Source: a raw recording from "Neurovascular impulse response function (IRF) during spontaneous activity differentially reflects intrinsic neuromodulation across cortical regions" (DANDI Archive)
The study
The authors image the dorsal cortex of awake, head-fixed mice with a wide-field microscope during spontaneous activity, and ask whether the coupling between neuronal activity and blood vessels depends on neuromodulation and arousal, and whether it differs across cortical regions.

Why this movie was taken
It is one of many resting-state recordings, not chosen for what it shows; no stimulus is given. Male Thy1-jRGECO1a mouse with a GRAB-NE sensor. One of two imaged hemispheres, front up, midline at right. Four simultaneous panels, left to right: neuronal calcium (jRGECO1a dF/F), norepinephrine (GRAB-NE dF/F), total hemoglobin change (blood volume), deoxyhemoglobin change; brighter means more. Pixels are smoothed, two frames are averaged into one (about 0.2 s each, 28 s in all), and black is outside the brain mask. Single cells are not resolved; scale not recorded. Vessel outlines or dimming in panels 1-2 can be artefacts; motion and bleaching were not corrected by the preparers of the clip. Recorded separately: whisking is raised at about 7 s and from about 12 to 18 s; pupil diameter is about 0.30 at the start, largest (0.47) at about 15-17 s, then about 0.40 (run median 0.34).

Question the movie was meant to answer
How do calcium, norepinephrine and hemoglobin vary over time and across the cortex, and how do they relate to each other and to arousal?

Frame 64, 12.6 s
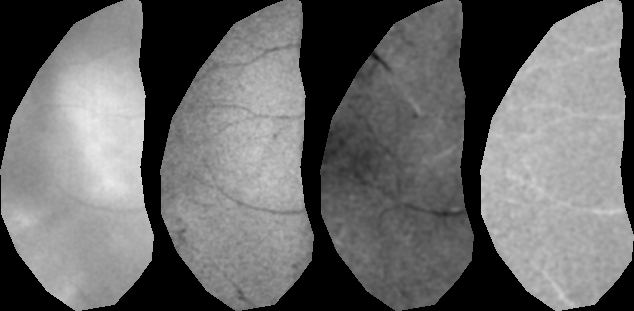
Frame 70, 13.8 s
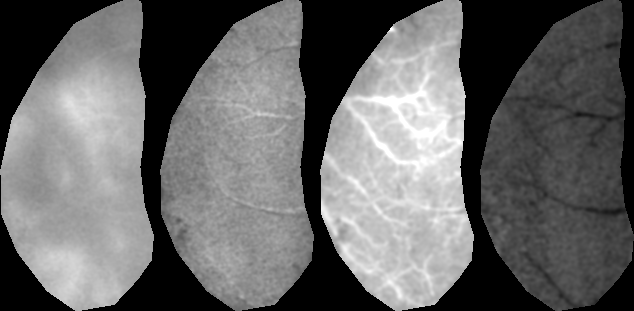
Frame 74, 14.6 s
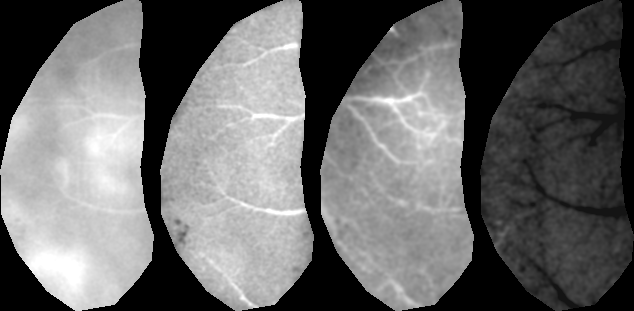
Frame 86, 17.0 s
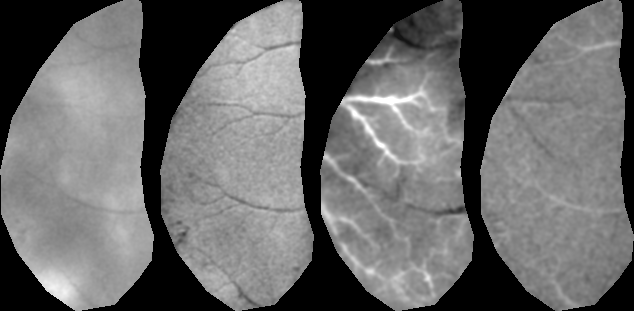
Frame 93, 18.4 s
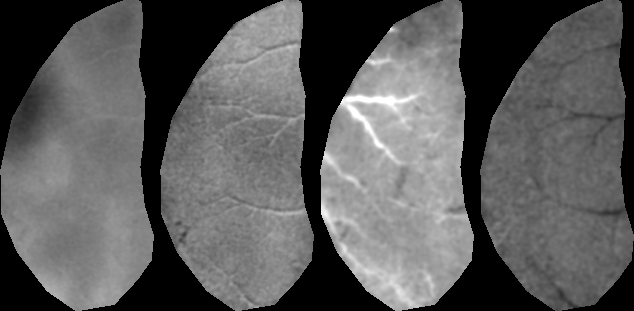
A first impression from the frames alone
The frontal pole loses blood while its neurons and GRAB-NE are near their highest, up to a sharp border with a filled arterial tree. Seen: from about 15.2 s the frontal pole is the emptiest region while calcium is high across the hemisphere, GRAB-NE is near maximal and the recorded pupil is largest. The trunks just behind it stay full, and the border is abrupt. At 25.6 to 26.4 s much the same frontal compartment instead fills as a unit after frontolateral firing. Known: local coupling predicts filling, and norepinephrine can constrict arterioles. Inference: the frontal pole may have stronger adrenergic constriction. Alternatively the border may follow an arterial supply territory (anterior versus middle cerebral) rather than a neuronal area, so one feeding artery could gate the whole compartment. Lost blood absorption would itself brighten GRAB-NE there, so the height of its signal is not independent evidence.

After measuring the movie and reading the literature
Front cortex loses blood during arousal
When one mouse became aroused, in two recordings, the front of its cortex lost blood while regions behind kept or gained it; the size of this difference followed how much less active the front's neurons were, although the cause was not tested.

No experiment here tests cause: there is no adrenergic block and no vessel tracing, and clear frontal emptying was seen in two clips of one mouse.

What is seen. When this mouse began a long bout of whisking and its pupil widened, blood volume first rose across the cortex and then parted by region. From about 15 to 17 s the frontal pole fell to its lowest level of the clip (-3.49 uM) while tissue behind stayed near or above zero and its arterial tree remained bright. The gap, -3.3 uM, is far outside its earlier range (-0.12 +/- 0.58). The image did not shift, and deoxyhemoglobin was almost equal in both places, which argues against motion or lighting. Two-frame averaging and slight smoothing cannot make such a gap.

Two parts of the first reading do not hold. The frontal neurons were the least active region: calcium rose about 3% against 10% or more behind. And the border is a slope some 55 rows wide, with a vessel lying across it.

A plain account follows. The front-centre difference in blood volume follows the difference in calcium about a second earlier, above a shifted-data null in six of six clips; norepinephrine alone does so in two of six, both this mouse. Learned outside the main event, the calcium relation predicts most of the gap (-1.74 uM, observed -2.25) while norepinephrine predicts almost none (-0.13). Learned from the other run, it predicts the emptying and the later frontal filling. Because blood fell although frontal calcium rose, something else must also remove blood. That this is norepinephrine is inferred; whisking, pupil and norepinephrine rose together.

Evidence against is real. In the second clip of this mouse, norepinephrine fits as well as calcium (0.83 and 0.86), and combining them overshoots. Calcium slopes differ fourfold between clips, and the frontal coefficient is lower than the central one in three. In the main movie, position predicts blood as well as calcium does. Up to a quarter of the gap is unexplained. Stronger frontal constriction, weaker frontal coupling or an arterial boundary therefore remain possible.

The phenomenon is not new. Frontal blood volume was reported to fall in mice during locomotion, with oxygenation rising as in somatosensory cortex (PMC6893036); a global pupil-linked component is also described (PMC4922613), and the dataset's abstract combines calcium with norepinephrine-linked constriction. What is left is the suggestion that weak local drive explains much of the frontal sign. The source paper could not be read and may already say so.

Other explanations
1. Stronger adrenergic constriction at the frontal pole (the reader's idea), about 15%. For: NE coefficient -0.84 front against about -0.57 central in the main movie; central coefficients predict only -1.27 uM when -3.51 was observed; NE alone does well in both movies of this mouse. Against: the posterior band is stronger still in the main movie (-1.15) and the front is not consistently strongest elsewhere; fitted outside the main event NE does not predict it; NE adds 0.02 of R2 to calcium difference. 
2. Weaker frontal calcium-to-blood coupling (regional difference), about 10%. For: lower frontal coefficient in 3 of 6 movies, and PMC6893036 reads it this way. Against: equal or nearly equal in both movies of this mouse and slightly higher in rec_16124024. 
3. Arterial supply boundary, about 7%. For: step at rows 45-62 and much the same compartment filling later. Against: gradient about 55 rows wide; local calcium predicts both signs. Arteries were not traced, and calcium and territory may overlap. 
4. Venous emptying or compression, about 5%. For: veins darken in HbT. Against: tissue away from vessels also empties. 
5. Motion, lighting or processing artefact, about 3%: shift 0.2 px or less, uniform deoxyhemoglobin, second run. 
GRAB-NE caution: front-minus-central NE mirrors HbT in the other four movies (r -0.86 to -0.95) but not in this mouse (-0.05, -0.06).

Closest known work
NEAREST: PMC6893036 (Zhang et al. 2019, Nat Commun; opened). In locomotion, frontal cortex showed a small fall in blood volume (reflectance rise, n=11 mice, p<0.001), with flow falling by HRF, while forelimb/hindlimb cortex filled; oxygenation rose in both, and frontal vasoconstriction is mentioned. Same: region, sign, oxygenation alike in both. Differs: locomotion rather than whisking/pupil, no NE sensor; frontal spiking and gamma rose and the authors infer region-specific coupling. Left as new: only that the frontal deficit followed the calcium difference (6 of 6 clips), with NE imaged at the same time. 
PMC4922613 (opened): local plus global pupil-correlated hemodynamics, noradrenergic tone suggested; visual cortex, no NE sensor. 
PMC11177117 (opened): a two-fluorescence, two-reflectance system with absorption correction; methods only. 
PMC11931294 (reference passages only): venous hemodynamic decrease on locomotion (from title and abstract). 
PMC4131012 (Huo, Smith, Drew 2014; not in the open collection; known only as a citation).

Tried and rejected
Band regression of HbT on Ca and NE put the NE kernel at the shortest lag allowed (0.4 s) in 5 of 6 movies, so its NE weights may include optical crosstalk. Replacing NE by coarse pupil gave mixed signs. Pixel correlation with calcium was not decisive: row position did as well in the main movie. A negative NE-HbT relation at high frontal calcium appeared in all six (r -0.52 to -0.86), but crosstalk could make it in four. Calcium difference plus NE fitted outside the event improved the main prediction (-2.14; observed -2.25) but worsened rec_16123997 (-4.65; observed -2.25). Registration found no motion.

